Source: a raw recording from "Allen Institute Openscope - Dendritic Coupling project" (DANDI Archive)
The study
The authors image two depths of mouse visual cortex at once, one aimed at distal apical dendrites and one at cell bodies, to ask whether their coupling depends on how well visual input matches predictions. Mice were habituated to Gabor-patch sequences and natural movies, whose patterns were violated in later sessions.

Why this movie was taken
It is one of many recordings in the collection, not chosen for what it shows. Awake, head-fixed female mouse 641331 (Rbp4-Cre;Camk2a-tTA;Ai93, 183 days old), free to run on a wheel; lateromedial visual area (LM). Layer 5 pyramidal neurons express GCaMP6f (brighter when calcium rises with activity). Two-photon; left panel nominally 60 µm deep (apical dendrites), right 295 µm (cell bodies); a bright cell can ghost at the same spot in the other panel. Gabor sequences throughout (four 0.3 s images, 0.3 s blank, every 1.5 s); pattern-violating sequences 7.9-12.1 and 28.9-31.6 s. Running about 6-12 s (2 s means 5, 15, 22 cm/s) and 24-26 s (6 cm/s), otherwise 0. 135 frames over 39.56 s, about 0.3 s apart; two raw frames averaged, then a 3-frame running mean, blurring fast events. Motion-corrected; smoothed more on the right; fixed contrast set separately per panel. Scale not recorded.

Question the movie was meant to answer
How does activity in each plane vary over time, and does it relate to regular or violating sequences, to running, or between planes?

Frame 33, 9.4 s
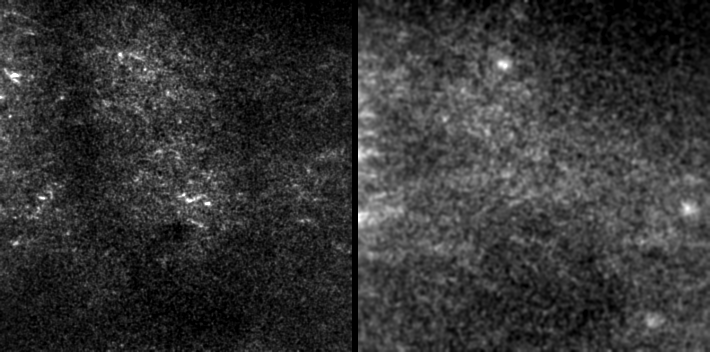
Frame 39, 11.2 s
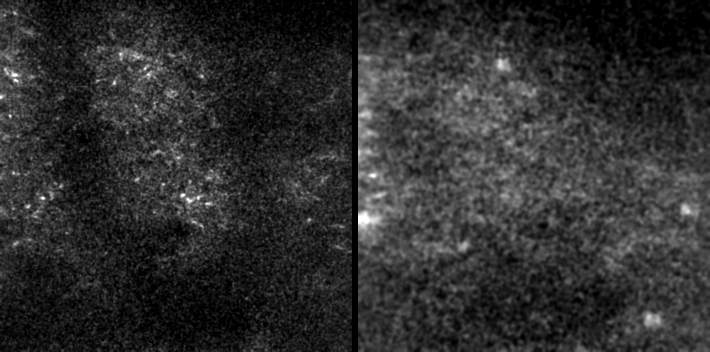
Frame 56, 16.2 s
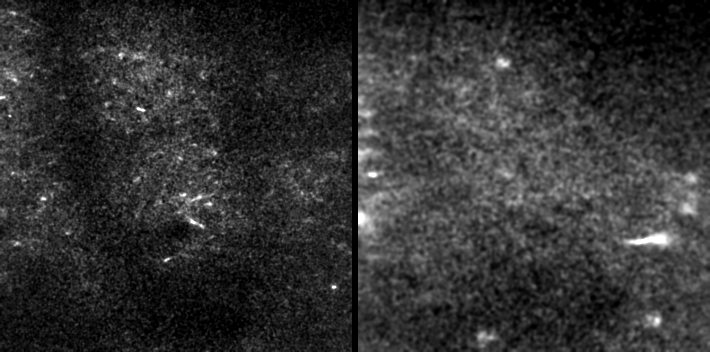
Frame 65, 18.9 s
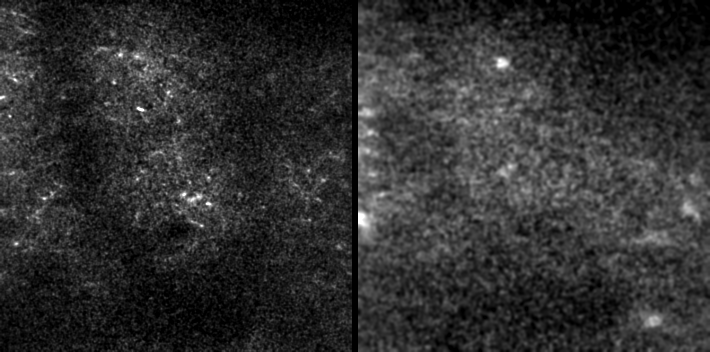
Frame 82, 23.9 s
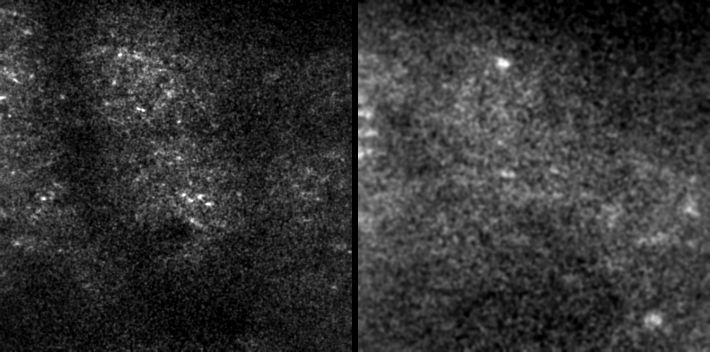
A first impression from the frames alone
Multi-cell and tuft co-activation at rest, outside running and violations. In the frames, the elongated neuron goes from a faint streak (15.6 s) to the brightest deep source (16.2 s). At least three other deep sources and several tuft segments stand out in the same window. The mouse is still and the sequences are regular. Most sources fade over 1-2 s, but the edge source lasts longer. The elongated cell's graded decay matches calcium clearance rather than a one-frame displacement. GCaMP6f is known to decay over about this time after a burst. I infer a spontaneous ensemble event or a delayed post-run state change, possibly reaching the tufts. One episode cannot exclude chance.

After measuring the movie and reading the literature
Eleven layer-5 sites brighten together once, at rest
Once in a 40-second clip, while the mouse stood still and saw its usual image sequences, eleven small sites in two depths of its visual cortex brightened at overlapping times, but the same sites showed no tendency to brighten together at any other time.

Against the finding first: the sites that brighten around 16 s do not behave as a group. Outside the event, their mean pairwise correlation is -0.025 (p 0.94 against shifted traces), and 1 of 11, the elongated cell, is active at 0 s. Other sequences recruit 0 to 2 of 11, apart from the one just after (7 of 11, partly decay). Whole-session recurrence, pupil and axial motion could not be tested.

What is seen is real. With the mouse still and the sequences regular, 11 of the clip's 66 detected brightenings peak between 15.9 and 17.1 s, 5 in the tuft plane and 6 in the deep plane. They include the elongated cell (z 13), the lower-border source, left-edge and far-edge sources, an isolated tuft point and segments beside the dark hole. Half-rises are spread over about 1.8 s. Several sites may belong to one arbor.

The crowding exceeds uniform chance (p 0.003-0.005) and survives 80-px merging (p 0.019). It is weaker when slow rate changes are kept (p 0.01-0.13), and absent in the tuft plane alone (p 0.20-0.88). The rest of the clip is not crowded (p 0.34).

Could processing have made it? The 3-frame running mean stretches each event and hides order below about a second, so it inflates overlap, but cannot create brightenings at separate sites. With a 3-frame window the excess remains (9 events, p 0.001). Fixed contrast clips the elongated cell. Choosing a 40 s excerpt prevents a recurrence test. Panels shrunk and smoothed blur neighbours together. Lateral motion is excluded and same-place crosstalk is slight; axial motion is not measured, and 5 of 11 sites lie near a border.

The cause is untested. Event counts in the two planes co-vary even without this episode (r 0.40), which fits loose shared fluctuation, but arousal was not measured. A sequence response is not supported (phase-locking p 0.41), yet images were always on, so 'spontaneous' is not shown. A post-run effect rests on one run.

In other movies, crowded windows exceed chance in 4 of 5 without merging and 0 of 5 with 80-px merging; in one, single arbors light many segments and ghost into the deep panel.

The record does not mention it. The nearest opened paper is PMC8376248, on coactive groups in layer 2/3; PMC6974354 reports layer-5 soma-tuft coupling within neurons. Epileptiform events are unlikely (PMC5604087). What is left is one overlap of 11 sites: ordinary activity, not a finding.

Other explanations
(1) A genuine one-off network or arousal event (about 18%). For: p 0.003-0.005 uniform, 0.019 merged. Against: one episode; jitter p up to 0.13; no pairwise link outside it.
(2) Delayed post-run change (about 8%). For: follows the 6-12 s run by about 4 s; the left-edge source rose at 11.2 s and the upper neighbour was brighter at 12.7 s. Against: at most 2 of 11 sites exceed z 3 in any sequence around and after the 24-26 s run, though that run was slower.
(3) Response to the regular sequence (about 6%). Half-rises are mostly 0.25-0.85 s after a sequence start if the grid is anchored at 7.9 s (inference). Against: other identical sequences recruit 0-2 of 11 sites, and all 66 events show no phase-locking (R 0.12, p 0.41). Images were always on, so 'spontaneous' is not established.
(4) Axial motion, crosstalk, border artefact or display (about 7%). Checks argue against lateral motion and same-place crosstalk; axial shift was not measured and my blur control was uninformative; 5 of 11 sites are near a border.
(5) Epileptiform event (under 1%). PMC5604087: 0/11 Rbp4;Camk2a;Ai93 mice without germline recombination, 4/4 with it; events are large and field-wide. Here 1.3% of deep-plane pixels pass z 3 against 0.5% at baseline.

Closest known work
Nearest: PMC8376248 (opened, passages): coactive groups above circular-shift chance in awake mouse visual cortex layer 2/3, spontaneous and evoked. Same: several cells active together beyond shuffling. Differs: layer 2/3, groups that recur over long recordings; here one layer-5 episode that does not recur.
PMC6974354 (opened, passages): within single V1 layer-5 neurons, soma, trunk and tuft transients are highly correlated at rest and running, with or without stimulation. Differs: same-neuron compartments; here tuft and soma cannot be linked.
PMC5604087 (opened, passages): epileptiform events in GCaMP6 lines; large and field-wide, unlike this.
PMC10860604 and PMC10192216 (opened, passages): same genotype and Gabor paradigm, single plane.
Left as new: only that one such overlap was seen in LM in two planes at once; no general claim.

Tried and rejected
Repeating ensemble within the clip: rejected (mean pairwise r -0.025, p 0.94; 1 of 11 active at 0 s). Sequence phase-locking: not found (p 0.41). Lateral motion: rejected. Same-place crosstalk: rejected for ten sites, a faint ghost for the elongated cell. Blur as an axial-shift control: uninformative. Crowding in the rest of the clip: none (p 0.34). Replication in other movies: 4 of 5 without merging, 0 of 5 with 80-px merging; in rec_15984322 single arbors light many segments and ghost into the deep panel. Correction to my first draft: the phase-locking result was in a check, and is now used.

